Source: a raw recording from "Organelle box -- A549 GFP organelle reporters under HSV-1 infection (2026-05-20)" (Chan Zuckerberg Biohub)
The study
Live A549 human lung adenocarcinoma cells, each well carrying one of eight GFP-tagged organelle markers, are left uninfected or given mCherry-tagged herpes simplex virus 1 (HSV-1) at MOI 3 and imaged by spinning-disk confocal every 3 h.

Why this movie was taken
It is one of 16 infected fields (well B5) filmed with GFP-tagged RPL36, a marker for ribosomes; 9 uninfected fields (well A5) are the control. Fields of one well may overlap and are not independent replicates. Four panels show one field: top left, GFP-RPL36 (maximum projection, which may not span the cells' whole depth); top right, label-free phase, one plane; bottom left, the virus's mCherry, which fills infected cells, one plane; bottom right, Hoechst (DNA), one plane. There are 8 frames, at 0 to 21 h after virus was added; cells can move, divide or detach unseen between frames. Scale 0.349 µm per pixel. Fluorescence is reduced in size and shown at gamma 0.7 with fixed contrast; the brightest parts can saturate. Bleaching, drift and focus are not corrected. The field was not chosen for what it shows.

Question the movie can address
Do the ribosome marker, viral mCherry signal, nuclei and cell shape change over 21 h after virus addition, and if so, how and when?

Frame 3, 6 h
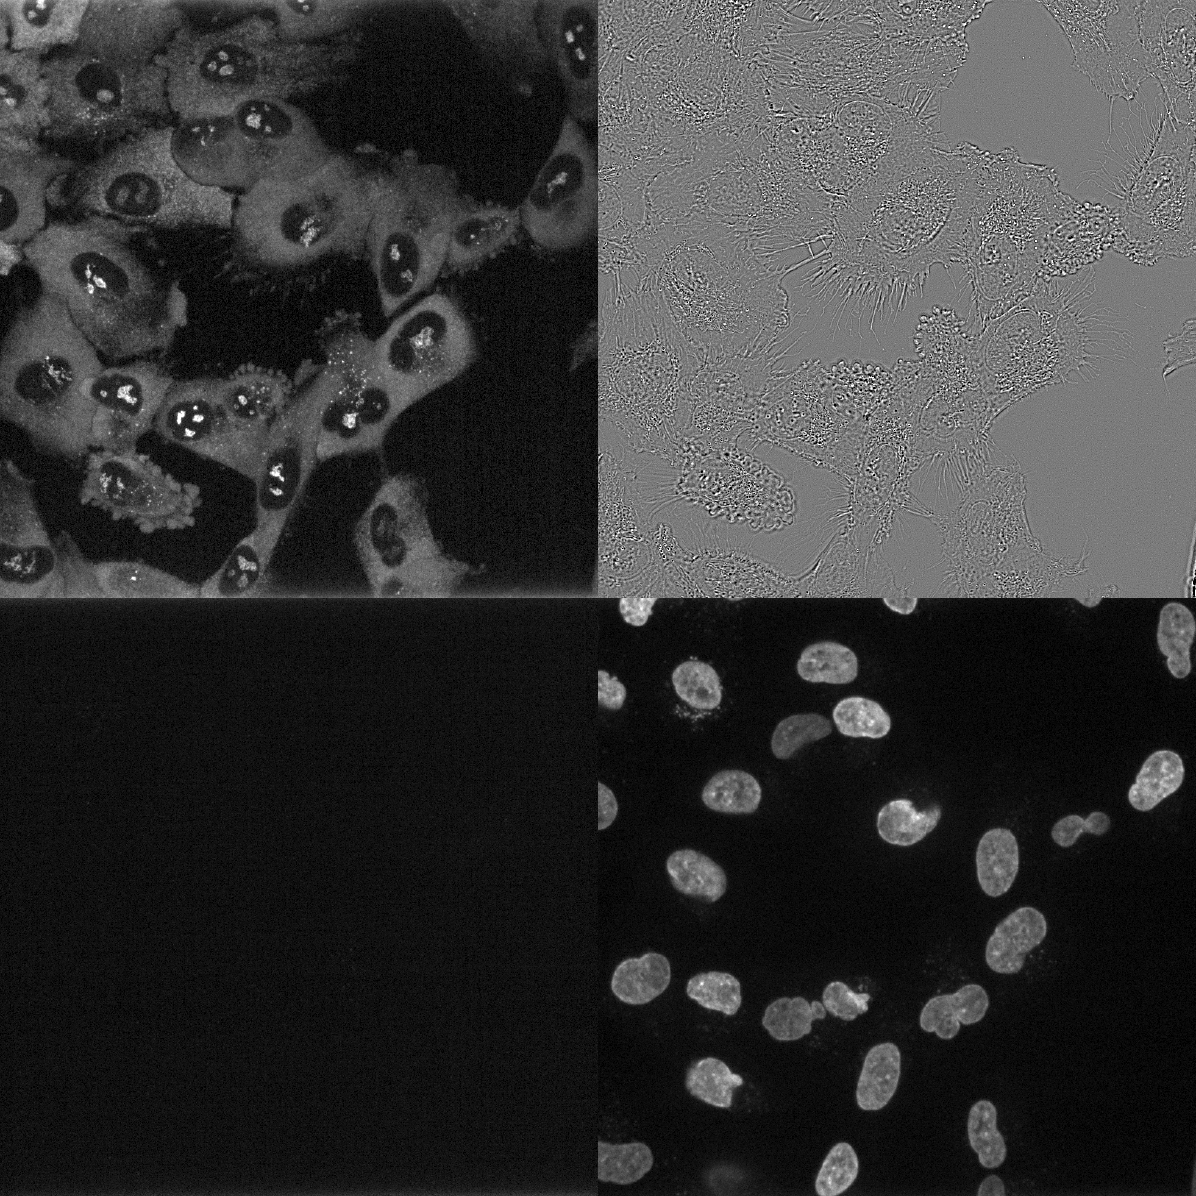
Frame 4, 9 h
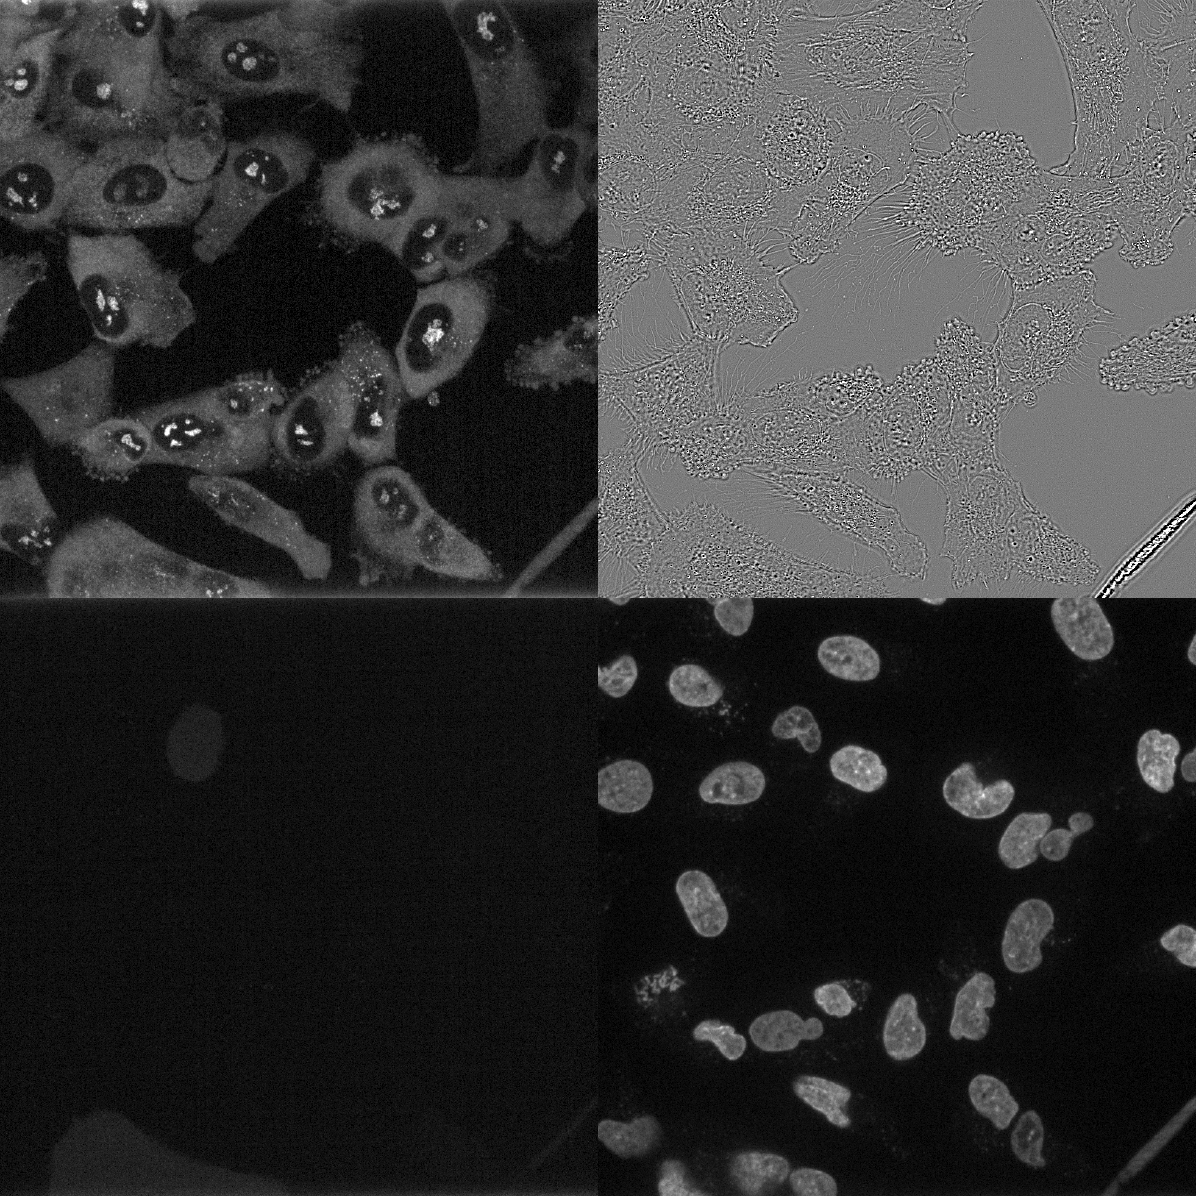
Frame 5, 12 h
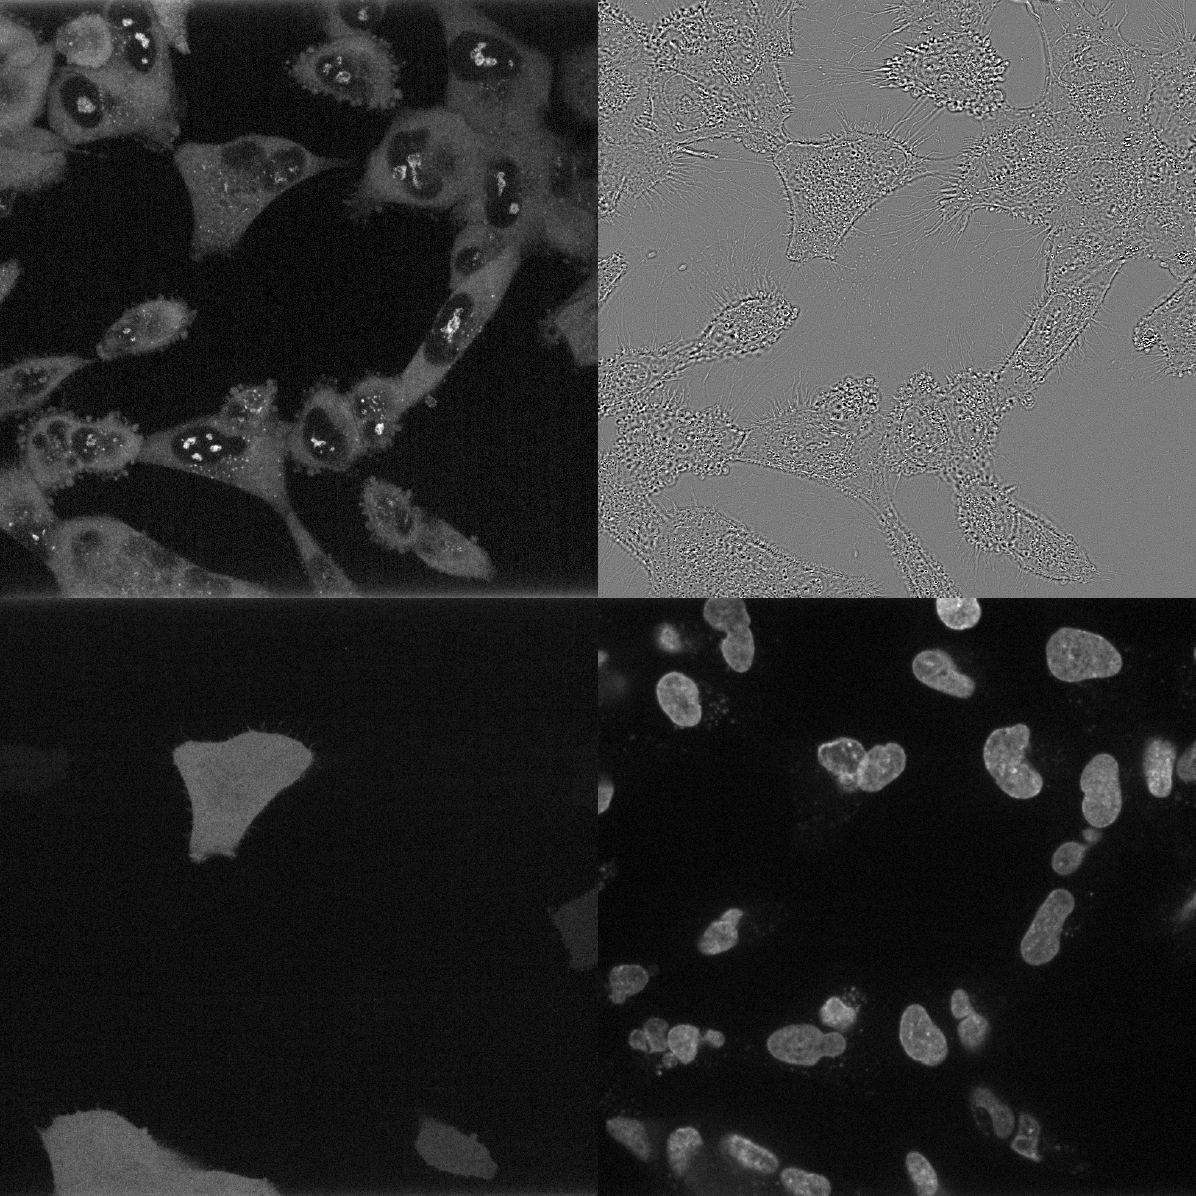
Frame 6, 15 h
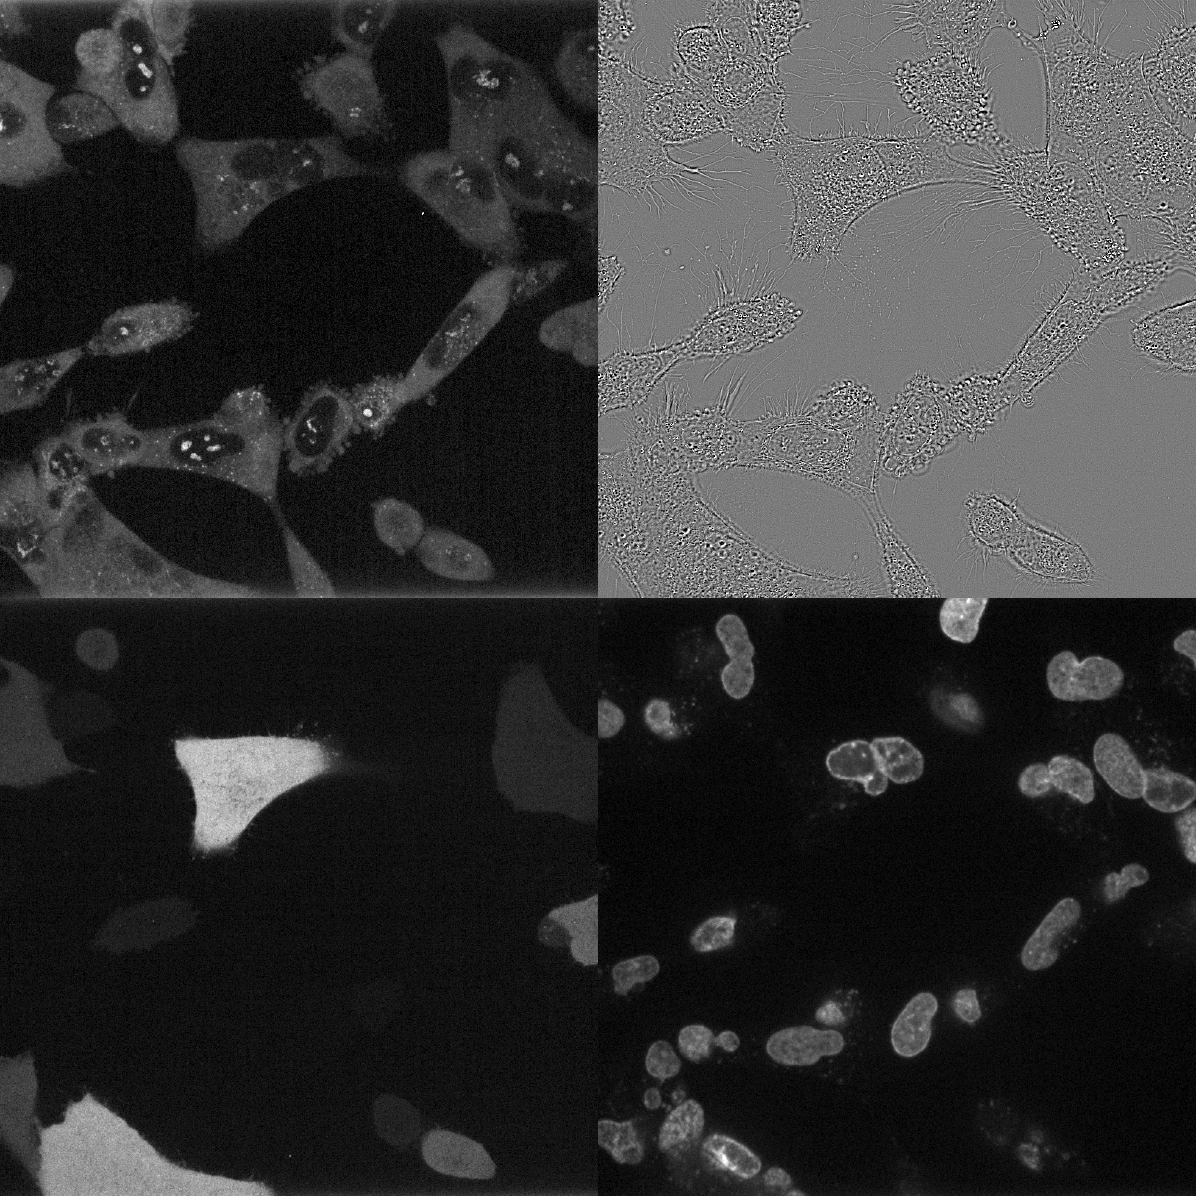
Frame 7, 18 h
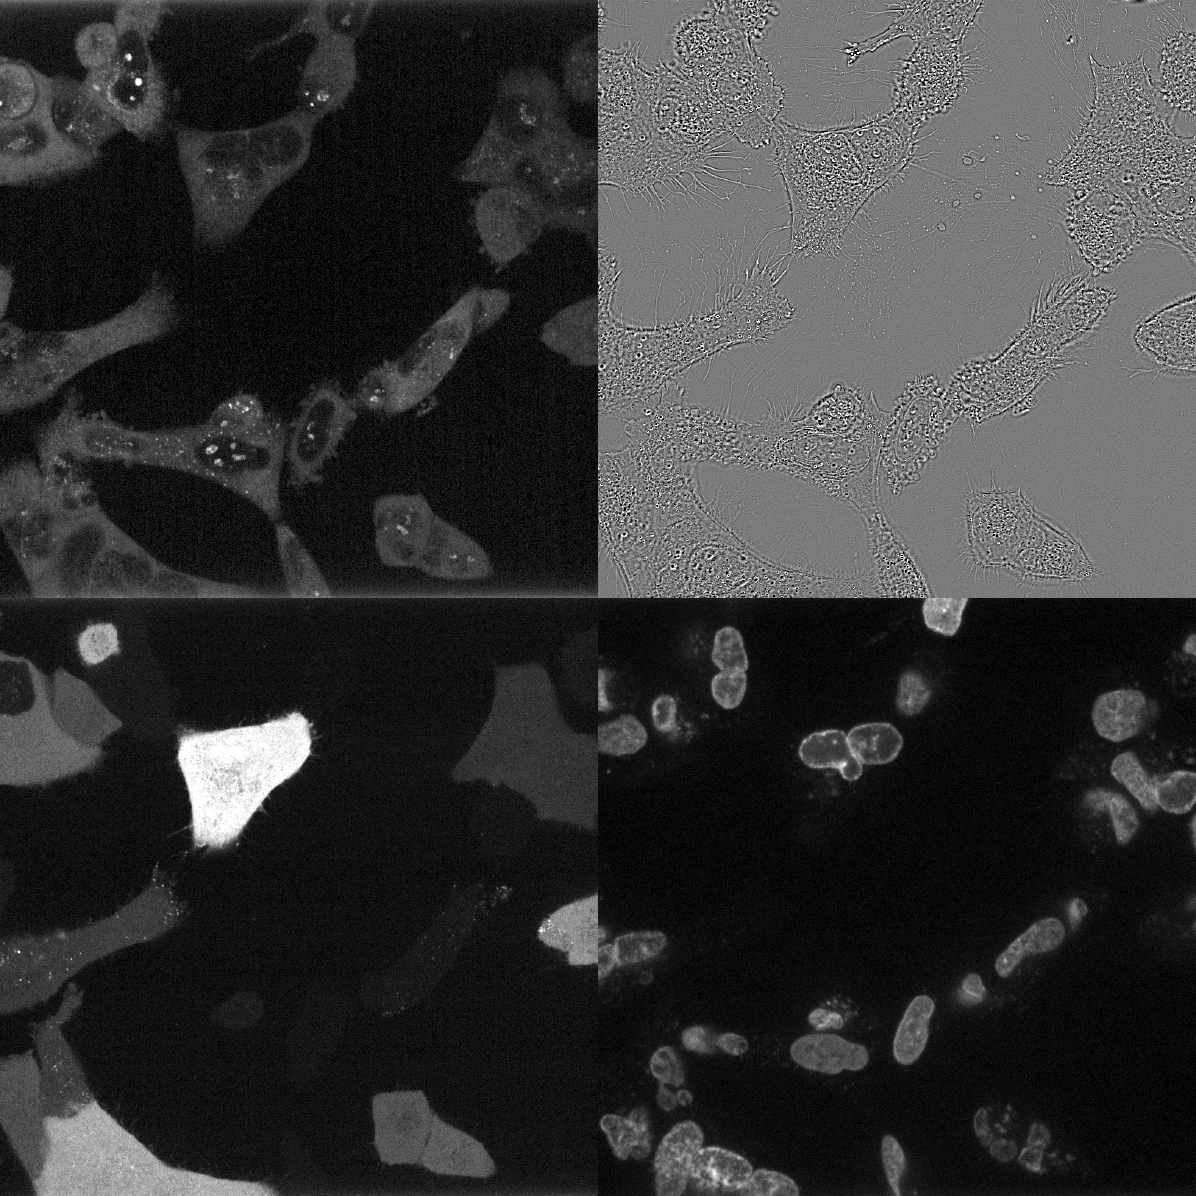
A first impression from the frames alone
Two nuclei in one mCherry-filled cytoplasm are at different infection stages, then converge. Seen: at 12 h one nucleus has a pale centre, Hoechst at the rim and no bright nucleoli, while its partner keeps textured chromatin and RPL36 foci; by 15 h both have rim Hoechst, and the foci are gone by 18 h. mCherry is uniform across the cell. Known: HSV-1 glycoproteins can fuse cells, and replication compartments push chromatin aside. Inference: recent fusion brought a less advanced nucleus into infected cytoplasm, giving a natural test of whether nuclear takeover follows shared cytoplasm or each nucleus's own viral genomes. The join happened unseen between 9 and 12 h.

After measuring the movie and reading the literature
Fused herpes-infected cell holds nuclei at different stages
After one herpes-infected cell appeared to merge with a still dark neighbour, the two nuclei in the shared cytoplasm looked different for at least three hours, and the neighbour's nucleus then lost its bright nucleoli; one similar event was followed in another field of the same well.

HSV-1 can make an infected cell fuse with its neighbour, so nuclei with different infection histories may share one cytoplasm. The tests that would prove this here cannot be run: there is no membrane marker, no viral DNA marker and no fusion-blocked control. The comparison that could be run, with unfused cells, partly went against a special effect of fusion.

What is seen, in one event: at 9 h a compact cell has just become mCherry-positive beside a flat, dark cell with bright RPL36 nucleoli. At 12 h a single outline fills the flat cell's footprint and holds two nuclei and a lobe, with mCherry equal over both (61.3, 59.7). Fusion between frames is inferred.

The nuclei differ beyond placement error at 12 and 15 h. Rim to core Hoechst is 1.84 against 1.07, then 2.56 against 1.28. Foci are 0.70 against 1.88, then 0.61 against 2.57. By 18 h the right nucleus has lost its foci (0.84). Its rim value overlaps the left's at 18 h but separates again at 21 h (1.38 against 2.09), so only the foci converge. Core CV does not separate the two nuclei, rim/core was equal at 9 h, and foci already differed at 6 h. GFP is a maximum projection, so some foci could be cytoplasmic; the Hoechst difference is single-plane.

One of three other infected movies, B_5_14, has a complete similar event: at 12 h equal mCherry over three nuclei, one with large nucleoli (6.16). By eye these are gone at 15 h, but the numbers are less clean (3.50, 1.65, then 2.19 at 21 h), with cytoplasmic spots nearby. An edge-cut example is in B_5_12. All are one well, and events were not counted systematically.

What it means is uncertain. Nuclei with foci fall from 84% at background mCherry to 11% at mCherry 60-120, so the right nucleus is unusual for its cytoplasm. But a seemingly unfused cell in B_5_10 keeps foci at mCherry 140. Lag is not proof of fusion. At MOI 3 the dark neighbour may already have carried virus, so shared cytoplasm and the nucleus's own genomes remain open as causes. The finding cannot serve as the reader's 'natural test'.

The record has no paper. The nearest paper opened, PMC5962101, shows fusion but, in the passages read, not per-nucleus stage. HSV giant cells and nucleolar remodelling by UL24 are known. What is left as new is a live sequence of unlike nuclei, in two events. Next: minute-scale imaging with marked nuclei and a viral replication marker.

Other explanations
1. Binucleate from the start (under 3%): one nucleus per cell and separate outlines at 6 and 9 h.
2. Two overlapping cells (about 5%): would be expected to leave an mCherry step or a GFP/phase boundary; none was seen by eye and mCherry is equal over both nuclei at 12 h. No membrane marker, so not excluded.
3. Unseen exchange: the compact cell left, and the neighbour divided or acquired another nucleus (about 2-3%). Identity across 9-12 h rests on position, footprint and nuclear shape, not on continuous tracking.
4. Focus or depth makes one nucleus look paler (under 5% as the whole cause): both are sharp in one Hoechst plane and GFP foci agree in direction.
5. Projection puts cytoplasmic GFP spots over R (under 10% as the whole cause in the main movie; a more serious worry in B_5_14).
6. Fusion is real but the nuclei merely differ by ordinary cell-to-cell variation in nucleoli and infection timing (live): foci already differed at 6 h and an unfused cell also lags.
7. Cause of R's later change: own input genomes or factors from the shared cytoplasm (both live; not tested).

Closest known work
Nearest opened: PMC5962101 (passages read). Wild-type HSV-1 KOS or 17 fuses Vero cells when given salubrinal; a syncytial gB mutant prefers to fuse with adjacent uninfected cells. Same: infected cell fusing with a neighbour. Differs: fixed cells or flow counts; no per-nucleus stage in the passages read. Left as new: a live sequence of unlike nuclei in one cytoplasm, from 2 events in one well.
PMC7767094 (passages read) and PMC8537622 (passages read): reviews; HSV giant cells with up to about ten nuclei are common. No nuclear asynchrony in the passages found.
PMC10535440 (passages read): UL24 redistributes nucleolin and B23; some UL24 mutants are syncytial. No live fused pair.
PMC6546242 (one passage read): viral proteins thought to spread between replication compartments within one nucleus; the search terms found nothing on several nuclei in one cytoplasm.
PMC13556964 (passages read): review of syncytial HSV-1; no per-nucleus timing found.
PMC4431828 (abstract opening only; not opened): VZV passes viral and cell proteins to human axons.

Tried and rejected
Automatic watershed splitting of the touching nuclei at 12 and 15 h misplaced the border and was dropped, though its 12 h rim values were equal. The 21 h whole-cell mCherry area merged neighbours. Automatic population rim/core barely separated mCherry classes (0.84-1.03), so it fails as a population stage test; only the nucleolar measure shows a trend. Of 12 nucleus-frames with mCherry of 55 or more and foci above 1.3, one is the fused pair itself; three (two cells) were inspected: the 12 h B_5_12 nucleus lies in an edge-cut multinucleate cell, and the B_5_10 one (12 and 15 h) appears unfused and is the counterexample. The other eight were not inspected. The bottom-left polykaryon of the main movie is cut by the edge and was not used. Not done: systematic count of fusions, lag per unfused cell, jittered rim measurement in B_5_14.

